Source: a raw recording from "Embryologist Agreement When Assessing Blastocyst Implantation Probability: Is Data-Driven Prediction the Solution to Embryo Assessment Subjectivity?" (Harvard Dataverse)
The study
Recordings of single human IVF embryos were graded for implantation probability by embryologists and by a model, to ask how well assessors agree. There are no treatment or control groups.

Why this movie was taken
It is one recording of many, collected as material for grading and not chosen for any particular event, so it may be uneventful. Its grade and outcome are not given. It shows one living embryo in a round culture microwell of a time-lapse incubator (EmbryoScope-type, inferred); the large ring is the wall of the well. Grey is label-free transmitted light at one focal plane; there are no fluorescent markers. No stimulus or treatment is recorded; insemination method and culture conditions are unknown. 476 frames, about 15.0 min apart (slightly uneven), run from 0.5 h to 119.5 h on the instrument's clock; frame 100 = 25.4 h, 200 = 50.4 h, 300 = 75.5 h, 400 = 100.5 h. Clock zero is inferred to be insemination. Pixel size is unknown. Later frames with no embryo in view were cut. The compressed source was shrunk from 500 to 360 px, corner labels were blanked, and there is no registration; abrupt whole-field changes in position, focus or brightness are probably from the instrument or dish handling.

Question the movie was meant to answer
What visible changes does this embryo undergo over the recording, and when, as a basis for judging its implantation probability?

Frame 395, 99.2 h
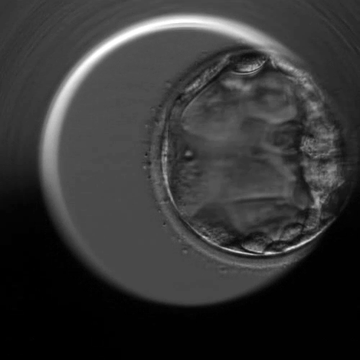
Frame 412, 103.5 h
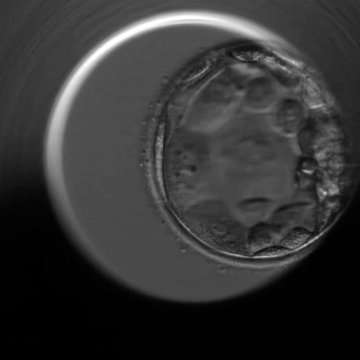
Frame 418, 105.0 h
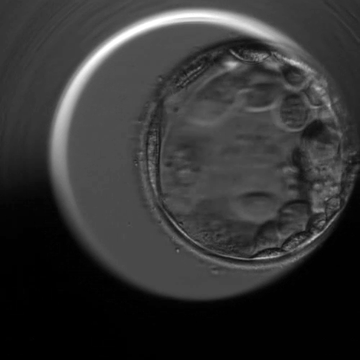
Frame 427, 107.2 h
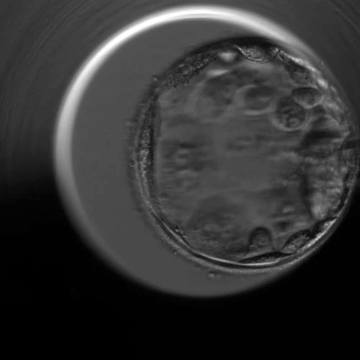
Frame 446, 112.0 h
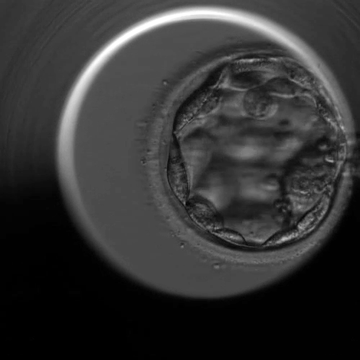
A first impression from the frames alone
A whole cell appears to leave the blastocyst lining, stays an intact sphere for about 20 h, and becomes a free body in the cavity. Frames: a wedge projects from the upper end of the granular mass at about 98.5 h and is a ring-edged sphere by 100.2 h. Its contents look coarse and clumped by about 107 h, while it is still beside the mass. It survives the collapse, then moves about a third of the embryo's width between 115.0 and 116.2 h past wall cells that barely move. Known: cells can be excluded from human embryos, and dying cells usually shrink, bleb and fragment. Inference: this cell keeps a round outline and similar size for most of a day, so it looks more like detached, vacuolating or slowly degenerating than rapidly apoptotic. Its internal change precedes its free movement, so damage may come before full release. Its origin, inner cell mass or overlying trophectoderm, is unknown.

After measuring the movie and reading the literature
Rounded cell leaves inner mass, later crosses cavity
In one human IVF blastocyst a single round, cell-sized body bulges off the inner cell mass at about 99-100 h, comes to look coarsely clumped without visibly shrinking, and at about 115-116 h shifts a third of the embryo's width across the fluid cavity; one of three other embryos checked also has a round body that comes off its wall and wanders in the cavity.

What cannot be tested comes first: there is no viability or DNA marker and only one focal plane, so whether this body is dying, has a nucleus, or is attached remains inference. The count is one body in one embryo.

As the blastocyst expands, a bulge appears on the cavity face of its granular inner mass. Between about 98.5 and 100.5 h it becomes a sphere with a complete rim, beside the mass and the upper wall cells; movement into focus may contribute. I followed it frame by frame to 119.5 h. It stays about 29-33 px across, roughly 23-24 um if the 152 px zygote is about 112 um. It does not break up or visibly shrink.

Its interior comes to look clumped from about 105 h. Measured contrast rises 1.6-fold between frames 399-418 and 430-442, with no trend in rim sharpness. Wall patches fall over the same span, but zona-debris, inner-mass and empty-well patches rise, and correcting for the last almost removes the trend. The clumping is visible; its size and timing are focus-limited.

The body survives the collapse at about 111 h and stays near the upper wall until about 115 h. Then it moves 78 px in 1.75 h in one direction, while wall, zona and well landmarks move 4-9 px, and stops near the lower-left wall. The first reader's sequence stands. Two phrases do not. 'Leaves the lining' is not shown: it emerges at the inner mass, though polar trophectoderm cannot be excluded. 'Free body' is doubtful: a loose cell this size should sink within seconds and diffuse about 10 um between frames (my estimate, density assumed), yet it stays near the side wall's plane with median steps of 2.4 um. A lightly tethered body that changed its attachment once fits better, unproven. A living, moving cell or an anucleate fragment remains possible.

One of three other movies has a comparable body: in NUCV_1397 a dome on the lower wall rounds up, leaves it and wanders towards the inner mass. Its origin differs. The other two show none by eye.

Cells in the blastocoel are already known. In fixed mouse blastocysts about a tenth of TUNEL-positive nuclei are extruded into the blastocoel or perivitelline space, and isolated ones are recorded in human blastocysts (PMC8085119). Live human imaging shows rare labelled cells inside the cavity (PMC7618924). The record does not mention the event; the source paper was not available. What is left is one continuous history of at least 19 h. Focal stacks with a viability dye would settle attachment and death.

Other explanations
1. Living cell that rounded up and moved, or was pulled by a cytoplasmic string, about 15%. For: directed move between two confined states, no shrinkage, texture trend focus-limited. Against: clumped, vacuole-like interior, smooth non-spreading outline; no string resolved.
2. Large fragment or vesicle without a nucleus, about 12%. For: no nucleus seen; smaller refractile debris at the ICM face at frames 412-418. Against: cell-sized, granular.
3. Out-of-plane trophectoderm cell still in the wall, carried by rotation, about 6%. For: single focal plane. Against: 78 px versus 4-9 px for tracked patches; closed circular rim. Floor and roof cells could not be tracked.
4. Two different bodies before and after the collapse or jump, about 5%. Against: continuity in size, rim and texture.
5. Mitotic rounding, about 2%. Against: over 19 h without division; human blastocyst mitoses last about 50 min (PMC7618924).

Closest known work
Nearest, PMC8085119 (opened): fixed mouse blastocysts; 9-10% of TUNEL+ nuclei were extruded into the blastocoel or perivitelline space; such escaped cells usually undergo secondary necrosis. It cites isolated TUNEL+ cells in these spaces in mouse and human blastocysts. Same: dying cells in the cavity. Left as new: only the continuous time course of one such body in one unlabelled human embryo.
PMC7618924 (opened): light-sheet imaging of human blastocysts; rare cells come to lie inside the cavity. Differs: living labelled trophectoderm-lineage cells.
PMC13059644 (opened): time-lapse ICM/TE fragmentation linked to aneuploidy. Differs: scores fragmentation; no whole body tracked in the passages read.
PMC9366165 (opened): cytoplasmic strings between ICM and mural trophectoderm, a possible tether.
PMC10310642 (opened, no passage matched) and PMC7539487 (abstract only): cells or debris expelled from human blastocysts as proposed self-correction; outward expulsion and sequencing.
PMC4820631 (abstract only): aneuploid fetal-lineage cells die by apoptosis in mouse mosaics.

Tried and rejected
Could the data handling produce it? The movie is one focal plane, compressed and shrunk to 360 px, with no averaging or registration. That cannot make a closed-rimmed sphere that persists over 70 frames. It can make apparent texture change (focus, compression), hide a tether or nucleus, and hide depth; 'emergence' could include movement into focus.
Field drift or dish handling as cause of the jump: rejected (patches 4-9 px against 78 px). In-plane rotation: patches do not follow the body; out-of-plane rotation is less well tested. Shrinkage at 431-439: misfits. Repeated frames in 385-476: none (minimum mean difference 1.9; maximum is the collapse at 442-443). NUCV diameters of 20-28 px: fit failures, not used. Focus as the cause of the texture rise: not excluded. Rim sharpness and wall patches are against it, zona-debris, ICM and empty-well patches rise too. My first report's flat control (19.8 to 19.3) used one patch and was too favourable. Brownian motion alone: the transit is directed, but step size by itself does not exclude diffusion.

